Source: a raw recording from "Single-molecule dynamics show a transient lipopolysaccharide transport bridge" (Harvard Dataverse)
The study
The authors film single dye-labelled subunits (LptA, B, C, D or E) of the machine that carries lipopolysaccharide (LPS) from the inner to the outer membrane of bacteria (inferred to be live Escherichia coli), to learn how they behave in the cell.

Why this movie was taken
It is one of many recordings behind Figure 1, collected subunit by subunit at 0.1 s per frame for tracking. Here the labelled subunit is LptE, the outer-membrane lipoprotein. Cells are untreated, with no stimulus recorded; the file name mentions 20 µM IPTG and a JF dye, but tag and exact dye are not confirmed. Yellow to white: LptE by TIRF, which lights only the cell side next to the coverslip. Blue: cell bodies from one inverted phase-contrast still taken about 23 s earlier and repeated in every frame, so it cannot show change and may be offset. 150 frames, 0 to 15.2 s, the start of a 51 s recording; 30.7 µm spot-rich crop, 0.080 µm per pixel. Smoothed, background subtracted, fixed contrast; no bleach or drift correction. Spots can vanish by bleaching, blinking or leaving the lit zone; some may be dye on the glass.

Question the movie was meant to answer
Where are single LptE spots, do they move, and how long do they stay visible?

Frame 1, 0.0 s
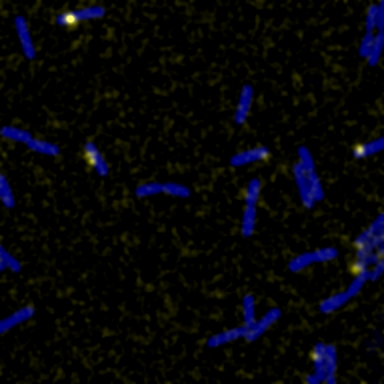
These rod-shaped bacteria, probably *E. coli*, build an outer membrane whose outer leaflet is LPS. In the Lpt machine, known from other work, the ATPase LptB with LptF and LptG extracts LPS from the inner membrane and pushes it through LptC and an LptA bridge to LptD, a β-barrel in the outer membrane. LptE, the lipoprotein labelled here, is anchored in that membrane's inner leaflet and partly plugs the LptD barrel (PMC10567701), helping it assemble and pass LPS to the surface. Tracking single LptE spots asks how freely it moves: LptE locked into LptD, and perhaps into a whole bridge, should stay nearly fixed, whereas unpartnered LptE might wander.

At the start, detectable LptE is sparse. Most cells show no clear spot, which probably reflects sparse labelling rather than missing LptE, since LPS transport is essential in *E. coli*. Clear signals sit near the end of one cell, at the tip of a rod cut by the field edge, at the tip of an isolated rod, and along the flank of a short cell, where an elongated patch may be two molecules or one moving during exposure. Other spots border cell clusters, and a faint one lies beside a pinched rod; these could be dye on the glass. Several rods are pinched at the middle, suggesting division and active envelope growth. One frame cannot show mobility.

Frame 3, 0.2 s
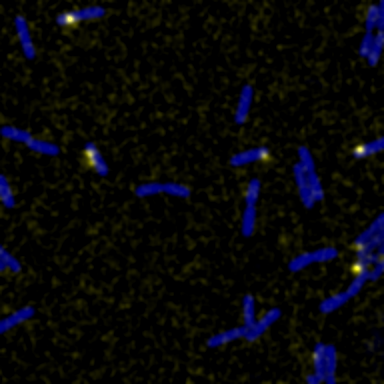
The brightest LptE molecules hold their places in the envelope over these 0.2 s: the one near a cell end and the one at a cell tip shift by no more than about 0.1 µm, too little to separate from localisation error. A protein diffusing at 0.1 µm²/s, a typical order for inner-membrane proteins in other work, would typically cover about 0.3 µm in this time, so such rapid wandering looks unlikely here. That fits LptE held by LptD, but the crowded, stiff outer membrane also slows proteins outside any bridge, so the interval cannot tell these apart.

On the short cell, the patch stays elongated along the flank in all three frames, which makes two or more neighbouring LptE molecules somewhat more likely than one smeared by movement. The signal beside the lower cluster drops by about half and partly recovers, while the lower spot beside the larger cluster brightens in place; both are probably dye flicker rather than LptE arriving or leaving.

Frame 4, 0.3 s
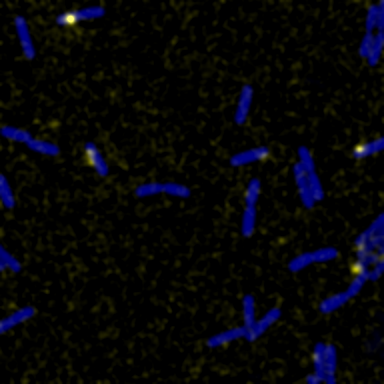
LptE still shows no clear travel along the envelope. The molecule near a cell end in the upper cell brightens in place, and the one at the tip of the rod cut off by the field edge stays put while dimming slightly. This extends the near-fixed behaviour expected of LptE seated in LptD, though 0.3 s is still too short to separate that from slow drift in a stiff outer membrane.

Signal falls at two other sites. At the tip of an isolated rod, LptE drops from a brief high at 0.2 s back to about its starting brightness, without sliding sideways, so ordinary dye fluctuation explains it without unbinding or travel around the pole. On the short cell, the flank patch dims but keeps both ends, so neither of two putative molecules has clearly switched off, leaving their number unsettled. The faint new speck off the cells barely exceeds background and is probably noise or stray dye.

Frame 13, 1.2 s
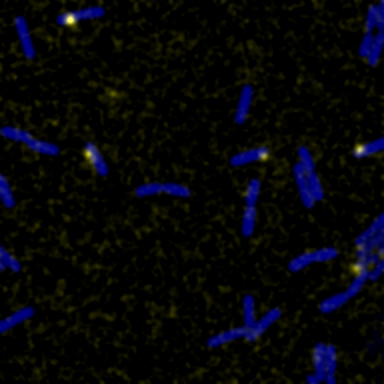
LptE stays confined at its envelope sites for almost another second. The molecules near one end of the upper cell and at the tip of the edge-cut rod remain within about 0.1 µm, where free diffusion at 0.1 µm²/s would typically carry them about 0.6 µm. This strengthens the case for LptE held in LptD, without proving a complete bridge, since outer-membrane crowding can also confine proteins.

At the isolated rod's tip, LptE dims to about two thirds around 0.7 s and is brighter than at the start from 0.9 s, always at the same position, so blinking or other dye fluctuation fits better than loss or exchange of the molecule. On the short cell, the flank patch fluctuates and ends weighted toward one pole, because the part farther along has weakened while the poleward part has not. One of two molecules dimming would do this; one molecule making short excursions remains possible.

LptE signal also flashes at a left-edge cell's pole at 0.4 to 0.6 s, then is gone by 0.8 s, probably blinking, bleaching or briefly crossing the lit zone. Its short life says little about LptE binding.

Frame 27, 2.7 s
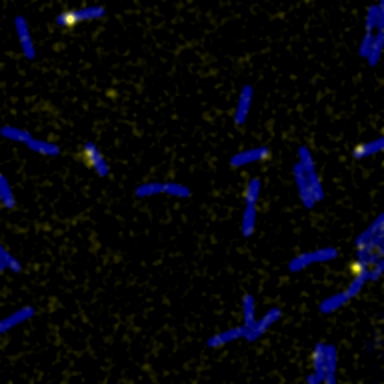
LptE remains anchored for another 1.5 s while its brightness changes sharply at one site. In the upper cell, LptE signal loses roughly a quarter of its brightness from about 1.4 to 2.4 s and then regains it, in place. The lost part is about as bright as one ordinary LptE spot elsewhere, so this site may hold several labelled copies, one of which went dark for a second; a single dye changing brightness or depth could look the same. Its position scatters by only about 0.03 µm with no growth over time, so free diffusion would have to be slower than a few 10⁻⁴ µm²/s. LptE at the tip of the edge-cut rod is just as steady. That is expected for LptE plugged into LptD, although outer-membrane crowding alone could produce it.

On the short cell, the part farther from the pole strengthens again, so lasting bleaching there does not explain its earlier weakening. Two LptE molecules with fluctuating dyes fit well.

The lower spot beside the larger cluster dims around 1.9 to 2.3 s, then brightens sharply in place, probably dye photophysics rather than new LptE arriving. A faint off-cell spot also stays in one place, probably dye on glass, a reminder that immobility alone does not identify membrane-bound LptE.

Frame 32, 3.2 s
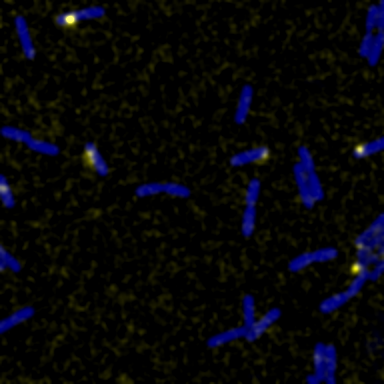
LptE stays held in place for another half second. The molecules near one end of the upper cell and at the tip of the edge-cut rod show no clear displacement, and LptE at the isolated rod's tip dims to about half and recovers at the same spot, supporting dye fluctuation over travel around the pole.

On the short cell, LptE signal keeps the same elongated shape, which two spots about 0.7 µm apart describe well. Both stay lit, with only small brightness changes that do not rise and fall together. That favours two separately anchored LptE molecules; a cell rocking on the glass would tend to brighten and dim both at once. The signal spills beyond the cell outline, which fits an outline taken earlier and slightly offset.

LptE signal appears on a left-edge cell only at 3.2 s. It is far too bright for noise, so dye recovery or entry into the lit zone is likelier. The off-cell spot persists to 3.0 s, then fades, consistent with dye on glass blinking or bleaching.

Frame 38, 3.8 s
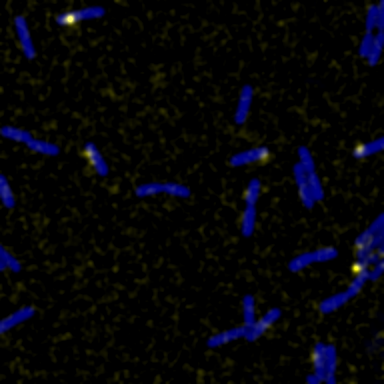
LptE remains confined, and its visible changes are mostly in brightness. The molecules near one end of the upper cell and at the tip of the edge-cut rod still hold position, now for 3.8 s. At the isolated rod's tip, LptE weakens around 3.4 to 3.5 s and is strong again at the same place by 3.6 to 3.7 s, a cycle that favours a fluctuating or blinking dye on anchored protein over unbinding.

On the short cell, the poleward part stays nearly constant while the part farther along weakens, recovers by 3.6 s and weakens again. Change at one end alone argues against directed travel and against the whole flank rocking, and fits two LptE molecules about 0.7 µm apart.

On a pinched, probably dividing rod, the faint signal on one flank, between constriction and pole, becomes clear at 3.5 to 3.8 s in the place it has held since the start. It could be anchored LptE or dye on the glass beside the cell. The left-edge cell's signal is lost within about 0.2 s, too brief to call a bound LptE. Signal beside the lower cluster strengthens to about 3.5 s, then weakens in place, probably dye fluctuation.

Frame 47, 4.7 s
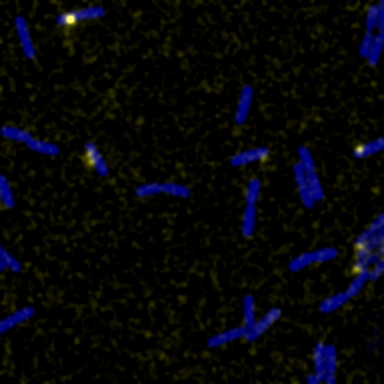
LptE on the short cell now looks more like two anchored molecules than one roaming molecule. The flank signal is weighted toward the pole at 3.8 s, but by 4.1 s it has two maxima, roughly 0.7 µm apart and lit in the same exposure, with the one farther from the pole brighter. It then stays elongated to 4.7 s, with both sites lit throughout. Two LptE copies, each probably seated in its own LptD, with dyes that fluctuate independently would do this without any travel. Fast hopping within one exposure or a rocking cell is less likely, but not excluded.

Beside the larger cluster, the lower signal falls in steps to about a quarter between 3.9 and 4.2 s, as its neighbour brightens, and recovers from 4.7 s. This is not LptE jumping across, because the first never disappears and both keep their places. The loss and return of most of the signal at one spot suggests several dyes there, or one with several brightness states, in LptE or in dye on glass.

The upper-cell and edge-cut-rod LptE remain fixed, while the isolated rod's tip signal dims again in place.

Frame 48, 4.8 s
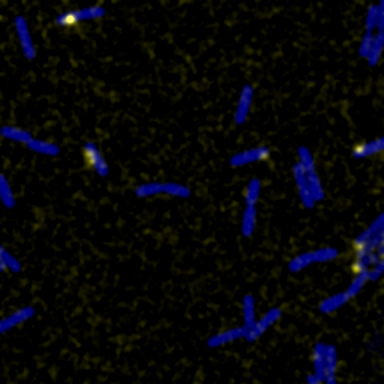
LptE shows no clear travel over this single 0.1 s step. On the short cell, the poleward signal brightens by about a quarter while the part farther along the flank stays lit at the same strength. The balance between them barely changes: the weight of the whole signal moves by only about 0.05 µm. One dye brightening at a fixed site is enough to explain that, so the step gives no evidence of a faster-moving LptE, and it adds little for or against two molecules.

LptE near one end of the upper cell and at the tip of the edge-cut rod keeps its position, as expected if LptD holds it. The isolated rod's tip signal persists, and both signals beside the larger cluster remain lit, so their small brightness changes need no binding or release.

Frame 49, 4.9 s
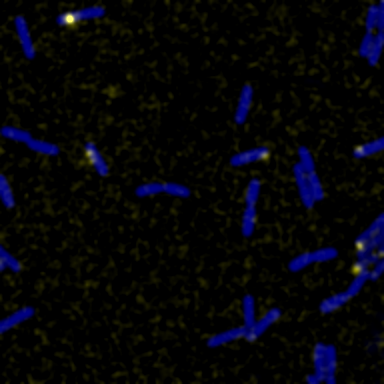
LptE stays in place over this 0.1 s step, and only its brightness changes. On the short cell, the flank signal fades along its whole length, more strongly away from the pole, yet both parts remain detectable where they were. Two anchored LptE molecules still explain this, but independent blinking does not specifically predict that both dim together. A small lift of that flank away from the glass would dim both at once, so cell rocking stays open; one step, close to ordinary flicker, cannot decide.

LptE in the upper cell remains bright and fixed, while LptE at the tip of the edge-cut rod dims without moving, more like dye fluctuation than release from LptD. The isolated rod's tip signal persists. Beside the larger cluster, one signal sharpens in place as its neighbour weakens slightly, giving no evidence of exchange between them. A faint patch away from any cell is probably noise or stray dye.

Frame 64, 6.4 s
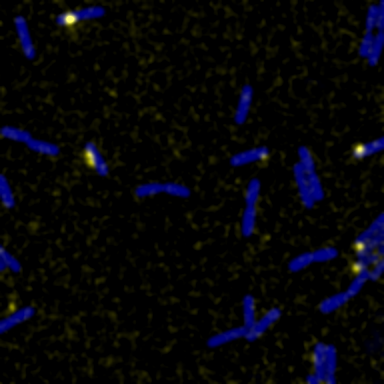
LptE is held within small stretches of envelope for another 1.5 s. In the upper cell its position still scatters by only about 0.03 µm after 6.4 s, so if it diffuses freely its coefficient is below about 10⁻⁴ µm²/s. This fits seating in LptD, or tight confinement by the crowded outer membrane. LptE at the edge-cut rod's tip regains full brightness in place, so its dimming was reversible, not release or bleaching. LptE at the isolated rod's tip falls to about half at 6.0 to 6.2 s, then recovers.

On the short cell, both LptE sites stay lit. The poleward one is strongest at 5.7 to 6.0 s and the farther one dips at 6.1 s, then returns, so the patch looks now compact, now long. Two fixed spots describe each of these exposures better than one spot placed anywhere between them, and their brightness changes are nearly unrelated. Two anchored molecules therefore remain the better reading, and neither roaming nor cell rocking is needed.

Beside the larger cluster, the upper signal climbs to its brightest at 6.0 to 6.4 s without moving, probably a second dye or a brighter dye state. A speck about 1 µm from a lower-left cell, at 6.2 and 6.4 s, is probably stray dye on the glass.

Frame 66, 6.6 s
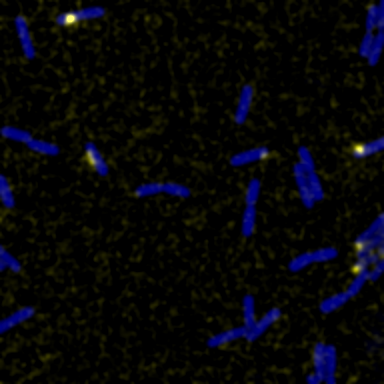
LptE on the short cell again shows two places along the flank. At 6.5 s the signal has two maxima lit in the same exposure, about 0.7 µm apart, the same spacing as at 4.1 s. By 6.6 s the poleward one has dimmed by about a third while the farther one is unchanged, so the patch looks like a fainter streak although both sites are still lit. Change at one site without the other fits two LptE molecules, each perhaps held in its own LptD, better than one moving molecule or a flank tilting out of the lit zone.

LptE in the upper cell and at the edge-cut rod's tip stays fixed. At the isolated rod's tip it drops to about half at 6.5 s and is back in place 0.1 s later, most simply a dye fluctuation. The speck near the lower-left cell is gone by 6.5 s, so it says nothing about LptE binding.

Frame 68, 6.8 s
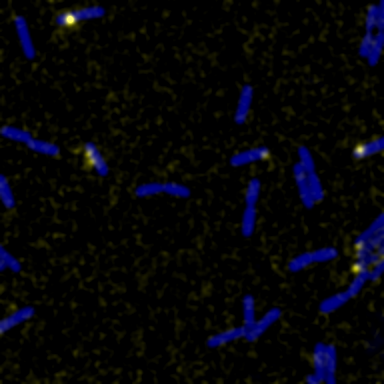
LptE on the short cell again lights two places along the flank, about 0.7 µm apart. Both sites are lit at nearly equal strength at 6.7 and 6.8 s, and they separate into two maxima in the second exposure. The spacing matches that at 4.1 and 6.5 s, and both sites have stayed lit between those moments, which favours two LptE copies held at separate places, perhaps each in its own LptD, over one wandering molecule. The signal seems to broaden outward past the outline at 6.8 s, but this could be noise, so I would not call it LptE movement.

LptE in the upper cell, at the edge-cut rod's tip and at the isolated rod's tip stays within about 0.1 µm, close to localisation error. The signals beside the larger cluster also keep their places, the upper one weakening slightly. The faint patch beside the short cell at 6.8 s barely exceeds background and is no evidence of LptE leaving.

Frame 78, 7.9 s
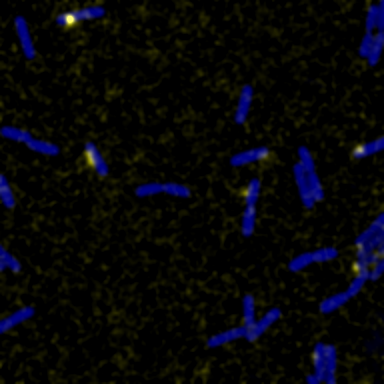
LptE signal on the pinched, probably dividing rod returns sharply at 7.0 s. It had been faint since about 4.4 s, and now brightens about fourfold in one step and stays bright through most of the interval to 7.9 s, on the same flank between the constriction and the pole where it has been since the start. Its position scatters by less than 0.1 µm. A step back to full brightness at an unchanged place fits a dye leaving a dark state on an anchored molecule, not new synthesis or insertion. Because the signal lies at the edge of an outline that may be offset, dye on the glass is also possible.

On the short cell, both LptE sites stay lit. The poleward one is brighter around 7.7 to 7.8 s and the two are about equal by 7.9 s, which needs only small independent changes at two fixed dyes.

LptE in the upper cell stays bright and fixed at 7.9 s. Beside the larger cluster, the upper signal falls by about half near 7.1 s without moving. Signals at the edge-cut rod's tip and the isolated rod's tip weaken in place, favouring dye fluctuation over travel.

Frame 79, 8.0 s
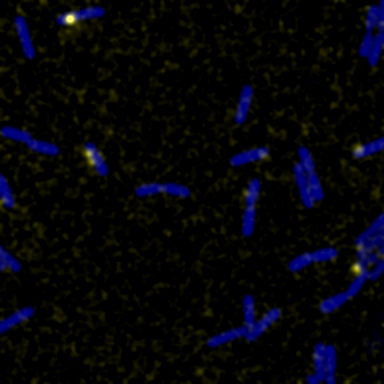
LptE on the short cell resolves once more into two maxima about 0.7 µm apart. Both sites were lit at 7.9 s too, as a continuous patch; within 0.1 s the farther one weakens and the poleward one becomes slightly brighter. The unchanged spacing adds weight to two LptE copies held at separate sites, probably each in its own LptD, with dyes that fluctuate independently.

LptE in the upper cell stays fixed. On the pinched rod, the flank signal drops by about 40% but remains at its place, and LptE at the edge-cut rod's tip dims further, while the lower spot beside the larger cluster brightens. These opposite changes argue against a focus shift dimming the whole field and fit fluctuation at individual dyes. The signal at the edge of the lower cluster also falls by nearly half.

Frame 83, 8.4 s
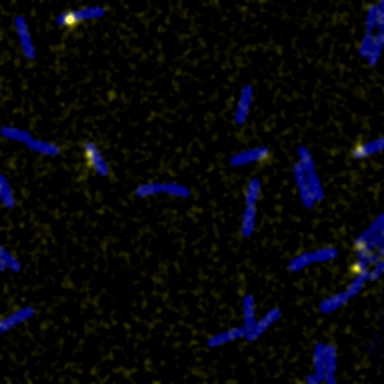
LptE on the short cell changes where it is brightest without leaving its stretch of flank. It is weighted toward the pole at 8.1 and 8.2 s, farther along at 8.3 s, and toward the pole again at 8.4 s, with both sites lit throughout. Such fast reversals between the same two ends fit two anchored LptE copies with independently fluctuating dyes.

The signal at the edge of the lower cluster, present since the start, fades almost to background at 8.1 s and stays there through 8.4 s. Bleaching or entry into a dark state would do this without LptE leaving its site.

Beside the larger cluster, the lower signal dips at 8.1 to 8.2 s, then both signals brighten in place by 8.3 s. That is not exchange of LptE between sites; coincident dye fluctuation or a local change in illumination depth is likelier.

LptE in the upper cell remains fixed. At the edge-cut and isolated rods' tips it brightens and dims in place. The pinched rod's signal is down to a trace by 8.4 s, which blinking or partial loss from the lit zone could explain.

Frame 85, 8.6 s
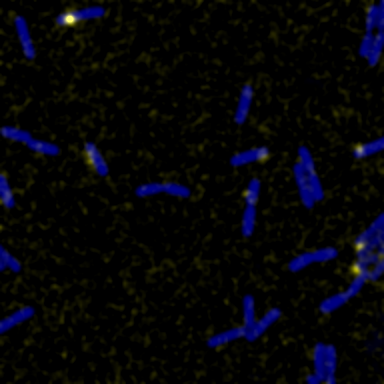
LptE brightens again on the pinched rod at 8.5 s, on the same flank between constriction and pole, and is still bright at 8.6 s. Permanent bleaching of a single dye therefore does not explain its weakening at 8.4 s. A blinking dye on slow or anchored LptE fits better, though brief loss from the lit zone or dye on the glass still could.

On the short cell, LptE is bright at both sites at 8.5 s. By 8.6 s the poleward site has lost more than half its signal and the farther site less than half, leaving the two about equal. Two anchored LptE copies still explain this if the poleward dye is starting to go dark within the exposure. The shared fall could also be the flank tipping away from the glass, but the two sites have not risen and fallen together before.

LptE in the upper cell and at the edge-cut rod's tip holds its place. The isolated rod's tip dims at 8.5 s while the short cell brightens, so a field-wide focus change is unlikely.

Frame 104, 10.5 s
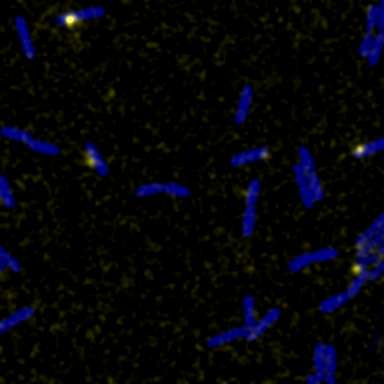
LptE on the short cell goes dark at one of its two sites. The poleward signal, steady since the start, falls from full brightness at 8.5 s to near background by 8.7 s and then stays at about a fifth of its former level to 10.5 s, while the farther site keeps both its brightness and its place. A steep loss at one site with no gain at the other is what bleaching or a long dark state of a single dye would give. It strongly supports two anchored LptE copies about 0.7 µm apart, and argues against one molecule moving between the sites and against rocking.

In the upper cell LptE has not moved beyond its scatter of about 0.03 µm in 10.5 s, so free diffusion would have to be below about 5×10⁻⁵ µm²/s. That fits LptE seated in LptD or trapped by the stiff outer membrane. LptE at the edge-cut rod's tip also holds its place.

Beside the larger cluster, the upper signal drops sharply at 9.1 s and stays dim but detectable while its neighbour persists, so part of its dye, rather than the whole spot, went dark. The pinched rod's signal lasts to 9.5 s, blinks off at 9.6 to 9.7 s and returns faintly. A two-frame flash recurs at 9.6 to 9.7 s at the left-edge cell's pole that lit at 0.4 to 0.6 s.

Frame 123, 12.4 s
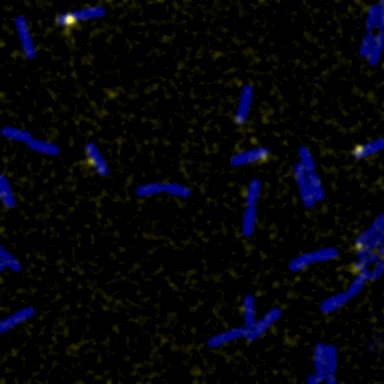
A dim LptE signal appears at the pole of a rod that had shown no lasting spot. From about 12.1 s to 12.4 s it is found at that pole in every exposure, which makes single-frame noise unlikely. Recovery of a dye, or a molecule entering the lit zone around the pole, would do this; the interval is too short to say whether it is held.

Beside the larger cluster, the upper signal, dim at 10.5 to 10.8 s, regains strength in place by 11.0 to 11.3 s, then weakens and is still visible at 12.4 s. A dim state of one or two seconds that reverses fits a dye switching state, with a second dye or dye on glass remaining possible. Its neighbour, about 1.8 µm away, peaks at 10.8 s, stays bright to 11.5 s, then falls in place to about a third by 12.3 s. Both are lit together, so LptE has not jumped between sites.

LptE in the upper cell and at the edge-cut rod's tip stays within about 0.1 µm, now for 12.4 s, consistent with long-lived seating in LptD or trapping by the outer membrane. On the short cell, the site farther from the pole keeps its full brightness, while the poleward site stays mostly dark apart from a weak return around 11.5 to 11.6 s.

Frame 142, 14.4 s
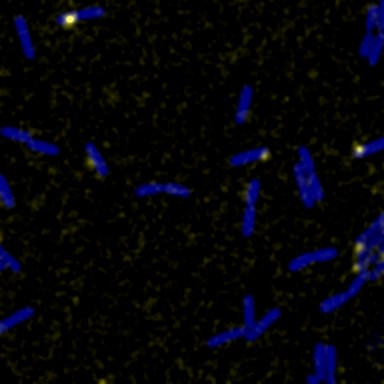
One dim LptE signal now travels. On the rod whose pole lit up from about 12.1 s, it sits at the tip until about 12.7 s, moves inward along the cell by roughly 0.4 to 0.5 µm by about 13.1 s, and then wanders in that region to 14.4 s. Its squared displacement grows with time, while equally dim fixed spots stay level, giving a rough coefficient of 0.02 to 0.04 µm²/s. This could be LptE not seated in LptD, or held more loosely than its neighbours; two molecules lighting in turn are less likely, because intermediate positions are seen. One dim track cannot settle it.

Elsewhere LptE keeps to the same sites. In the upper cell its displacement has not grown with time over 14.4 s, which fits a protein tethered to LptD or trapped by the outer membrane. At the edge-cut rod's tip, LptE dims at 13.5 s and recovers in place by 13.7 s, like dye fluctuation rather than release.

On the short cell, the farther site holds its brightness until 13.5 s, dips and recovers, while the poleward site stays dark, as expected of two copies, one with a bleached or long-dark dye. A bright fixed spot appears from 13.9 s at the field margin, away from any visible cell, probably dye settling on the glass.

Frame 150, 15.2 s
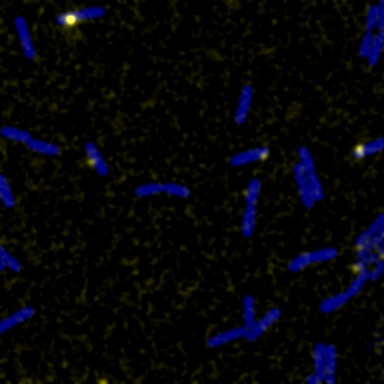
LptE on the short cell lights its poleward site again, weakly. It strengthens from 14.5 s to about half its old brightness at 14.8 to 14.9 s, showing two maxima about 0.7 µm apart, then fades by 15.2 s, while the farther site dips at 14.5 to 14.6 s and recovers. Return at the old place and spacing favours two anchored LptE copies, perhaps each in its own LptD. A long-dark dye flickering back, or a dimmer second dye at that site, would explain the partial return.

The mobile signal near the other rod's pole persists inside the pole to about 14.8 s and is gone by 14.9 s, through bleaching, blinking or leaving the lit zone.

LptE in the upper cell brightens but has moved less than 0.05 µm after 15.2 s, and the signals at the edge-cut and isolated rods' tips also hold position. This persistence fits LptD-bound LptE, but outer-membrane trapping would look the same. Beside the larger cluster, the upper signal fluctuates and is weaker at 15.2 s while its neighbour persists. Because many of these signals fall and return in place, spot lifetimes here probably report dye behaviour more than LptE binding.

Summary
Known from other work: the Lpt machine carries LPS from the inner membrane, through an LptA bridge, to LptD in the outer membrane. LptE, a lipoprotein, partly plugs the LptD barrel (PMC10567701). LptE held there should hardly move, and outer-membrane proteins in general have been found immobile (PMC11912417).

The movie shows sparse LptE that mostly stays at fixed sites. In the upper cell it scatters by only about 0.03 µm from 0 to 15.2 s, with a reversible loss of about a quarter of its brightness at 1.4 to 2.4 s. At the edge-cut and isolated rods' tips it also holds position while its brightness fluctuates.

On the short cell, two sites 0.7 µm apart are lit together until 8.5 s. The poleward one then falls to near background by 8.7 s, returning only weakly (for example at 14.8 to 14.9 s), while the farther one is unchanged: probably two anchored copies, one dye bleached or long dark. A pinched rod carries a faint, intermittent signal at one place from the start. Beside the larger cluster, two signals change brightness in steps but never vanish. A signal at the edge of the lower cluster is lost at 8.1 s. One dim LptE signal does travel: from a rod's pole inward by about 0.5 µm between 12.1 and 14.6 s.

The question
The movie answers partly. Clear LptE signals lie near cell ends, at tips and on one flank. Those bordering clusters or the pinched rod could be dye on glass, and a bright fixed spot that appears at 13.9 s away from any visible cell shows how well such dye can imitate LptE. Movement is answered best: the steadiest LptE would need a coefficient below a few 10⁻⁵ µm²/s if it diffused freely, whereas the one mobile signal gives roughly 0.02 to 0.04 µm²/s from a single dim track.

Lifetime is answered poorly. The steadiest spots outlast this 15.2 s excerpt, while others flash for two or three frames. Because signals return in place, disappearance does not measure unbinding. Immobility cannot distinguish LptD binding from outer-membrane trapping.

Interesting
1. The mobile signal is perhaps a thousand times faster than the fixed ones, so some LptE may not be seated in LptD. Confidence is low to moderate: one dim track lasting about 2.5 s. Many tracks in cells with extra LptE or depleted LptD would test whether a mobile pool grows.

2. The upper cell's signal is two to three times brighter than most others, and it and the cluster spots change by amounts similar to one ordinary spot, so some sites may hold several LptE copies. Other work finds LptD in islands spread over the outer membrane (PMC11912417), which could gather them. Confidence is low to moderate, since one dye can have several brightness states and some spots may be on the glass. Counting bleaching steps against a single-dye standard would tell.

3. The short cell's two sites change brightness independently, and one goes dark without the other gaining, which argues for two LptE copies and against one roaming molecule or a rocking cell. Confidence is moderate to high for two sites, low for LptD as the anchor. Two-colour tracking of LptE and LptD, and LptE mutants with weakened LptD binding, would test whether LptD holds them.

